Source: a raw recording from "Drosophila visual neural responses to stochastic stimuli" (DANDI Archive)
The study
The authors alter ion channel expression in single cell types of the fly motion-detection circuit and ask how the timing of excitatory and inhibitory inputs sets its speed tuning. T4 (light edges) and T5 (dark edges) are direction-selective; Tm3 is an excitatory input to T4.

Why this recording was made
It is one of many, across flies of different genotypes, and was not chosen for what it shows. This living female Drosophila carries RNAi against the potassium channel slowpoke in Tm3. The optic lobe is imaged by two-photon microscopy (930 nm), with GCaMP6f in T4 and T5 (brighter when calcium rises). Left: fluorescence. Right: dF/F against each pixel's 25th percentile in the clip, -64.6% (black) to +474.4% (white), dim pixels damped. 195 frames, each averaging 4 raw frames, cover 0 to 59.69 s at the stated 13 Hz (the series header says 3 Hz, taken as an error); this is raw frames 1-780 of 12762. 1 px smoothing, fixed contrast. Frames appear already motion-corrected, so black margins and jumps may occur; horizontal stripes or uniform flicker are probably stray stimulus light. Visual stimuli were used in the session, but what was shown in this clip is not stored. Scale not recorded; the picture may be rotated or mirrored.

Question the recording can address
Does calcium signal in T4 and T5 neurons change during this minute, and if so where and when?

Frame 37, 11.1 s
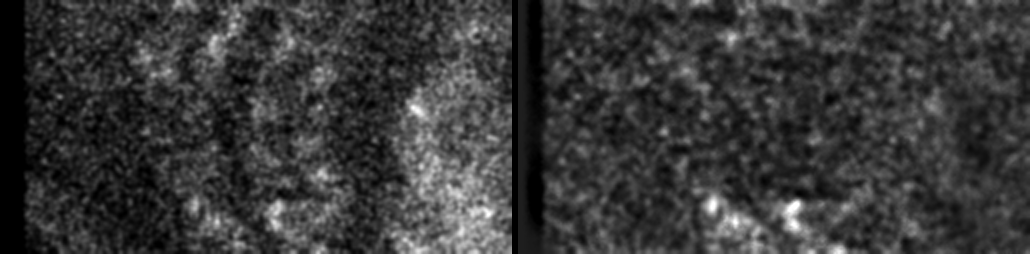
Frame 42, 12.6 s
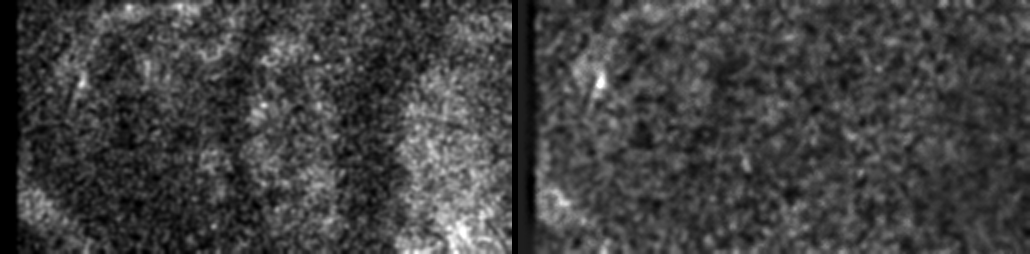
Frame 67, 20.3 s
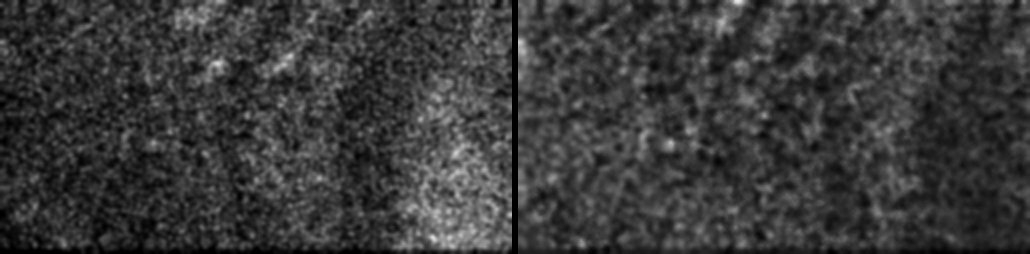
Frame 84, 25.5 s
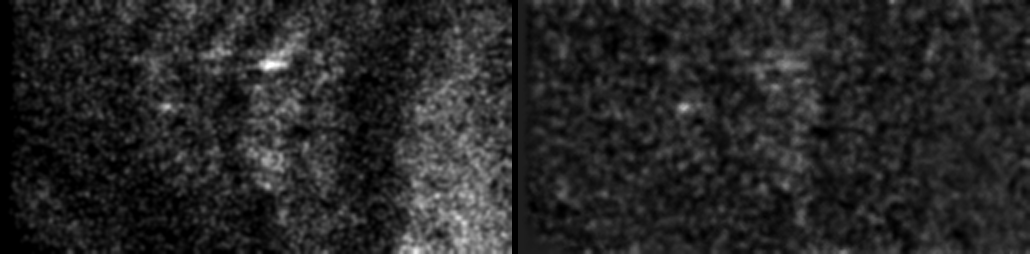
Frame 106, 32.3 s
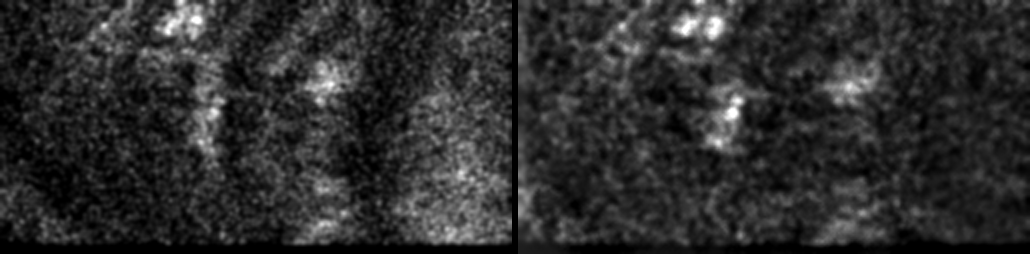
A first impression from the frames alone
The same layer carries an upward wave in one light rise and a downward wave in the next. Active sites climb band 3 at 11.1-12.3 s and descend it at 33.8-35.7 s, both while stray light rises. The upward wave comes with band 1, whereas the downward one is mostly alone. Terminals of one layer should share a preferred direction, so opposite sweeps along the retinotopic axis need an explanation. Inference: the edges move obliquely, or roughly across the band's map axis, so their tilt or order sets the sweep. Alternatively, this band mixes subtypes, or altered Tm3 timing weakens direction selectivity. One fly cannot separate these.

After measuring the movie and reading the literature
One fly motion layer answers two opposite sweeps
In this fly one layer of motion-sensing nerve endings lit up from bottom to top during one light edge and from top to bottom during the next, and the same was seen in one of five other flies; a likely but untested reason is that the two edges crossed the visual map in opposite senses while both moved partly in that layer's preferred direction.

Two limits come first. The edge directions are not stored and the source paper could not be opened, so the cause is untested. And one band carrying both sweeps is clear in 2 of 6 movies, neither of them a control.

T4 and T5 axons end in four lobula plate layers, each with one broad preferred direction and each a map of visual space. The first reader saw the third of four bands light up from bottom to top in one light rise and from top to bottom in the next.

That is real in this fly. After registration and stray-light subtraction, activity climbs band 3 over frames 37-43 and descends it over frames 111-117, at the same depth. Against shuffled positions both directions reach p=0.003, while quiet windows show none. Simple site order is strict in the first (rho -0.93) but only rho +0.55, p=0.10 in the second, because of one weak site. Tissue shifts are too small, and averaging four frames cannot build a six-frame sweep.

Band 1 rises with the first sweep. The second is not quite alone: band 2 is active and band 4 has a faint downward component, but band 2's order is not significant here. Nor are band 3's dark-edge responses ordered in this movie.

The light rises and falls on the same frames in all movies. In 4 of 5 other flies, two controls included, two neighbouring layers sweep in opposite order in the two rises. The reversal of order therefore belongs to the stimulus. A third band joining both is clean in one of these, a fly with slo overexpressed in Tm3 (rho -0.98 and +0.97). One control hints at it, another control and an RNAi fly do not show it, and one movie is silent.

I infer that the edges reverse along the map axis while sharing a component along band 3's preferred axis, or that band 3 holds two obliquely tuned subtypes (65%). PMC8769539 reports such subtypes in the two horizontal layers, and PMC5047565 shows diagonals driving parts of two layers. Against this, band 3 is almost as biased to the second sweep as band 2 (-0.29 v -0.32), and bands 2 and 4 light up before the sweeps, unexplained. Cardinal edges with broad tuning (17%) and mixing from crossing axons or axial blur (12%) remain open. A Tm3 effect (about 5%) is disfavoured by the overexpression fly but not excluded.

What is left as new is a display, in two flies, of a known kind of tuning read out as a wave. The stimulus log and single-terminal tuning would settle it.

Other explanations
(a) Strictly cardinal edges along the map axis, with band 3 responding through broad or locally tilted tuning: 17%. For: directions unknown; band 3 biased to B. Against: band 3 is the strongest band in B (108 v 60 in band 2). 
(b) Signal mixing: axons crossing band 3, or optical blur from bands 1 and 2 above or below the plane: 12%. For: the faint B sweep inside the A layer of 667; a downward component in band 4 in B (p=0.003), which crossing axons would predict. Against: in A, band 3 (65) exceeds band 2 (24-30) lying between it and band 1, so in-plane blur from band 1 fails; in B, band 3 exceeds band 2. Axial blur was not tested. 
(c) Tm3 slo knock-down weakens direction selectivity in band 3: 5%. Against: the same double sweep in one Tm3>Slo fly; opposite sweeps in both controls. For: no control shows a clean third band, and the other responsive RNAi fly (275) does not show it either, so genotype cannot be compared. 
(d) Tissue motion or stray-light stripes: below 1%. Sweeps span about 200 px; residual shifts are at most about 6-8 px, and bands differ in the same frames.

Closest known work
NEAREST: PMC8769539 (opened, passages): T4/T5 terminals imaged with ON and OFF edges in eight directions; layers A and B each contain two subtypes tuned to different diagonals, C and D one class each. Same: one layer can answer edges with opposite vertical components. Differs: tuning per terminal, no wave order, no Tm3 manipulation. LEFT AS NEW: only the display of both retinotopic sweeps running opposite ways in one band, in 2 flies; it needs no new principle. 
PMC5047565 (opened, passages): diagonal gratings activate parts of two vector-correlated layers; frontward-up and frontward-down use separate parts of the frontward region. Differs: gratings, no sweep order. 
PMC12488493 (opened, passages): T4 preferred directions are non-cardinal away from the eye's centre; no terminal waves. 
PMC13211874 (opened, passages): ON/OFF edges used to select T4/T5 terminals; no sweep analysis. 
PMC8371135 (opened, passages): nothing on layer sweeps. 
PMC5582866 (seen in search only, not opened): four cardinal subtypes.

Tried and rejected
COULD PROCESSING MAKE IT? Averaging 4 raw frames gives 0.31 s steps; each sweep spans about 6 steps, so averaging cannot create the order, though it blurs speed. The picture is presented as one plane, so axial blur could mix layers (not tested). The dF/F panel was not used for the timing. The excerpt is raw frames 1-780 of 12762, so each full sweep is seen once per fly and trial-to-trial repeatability is unknown. Unregistered frames were not trusted (frames 36-37 differ by 8 px). 

RESULTS AGAINST OR NULL: band 3 site order in B p=0.10; band 2 in B p=0.79; main-movie dark sweeps in band 3 p=0.31 and 0.48; same-pixel timing in the main-movie falls does not invert (rho +0.59), nor in 225 (rho +0.07); no third layer with both sweeps in 150 or 275; band 1 site order in A p=0.10, although its shuffle test gives p=0.003. 

DROPPED: the earlier use of whole-field same-pixel rho (for example -0.99 in 667, and the inner-region -0.92 of) as evidence for a shared layer, since pixels between two opposed layers can give it by blur; it shows stimulus reversal only. The inner depths of 667 beyond about 160 are unusable because the sampling lines converge. The first shuffle test for the line scan was left unfinished in a check and was completed in a check.

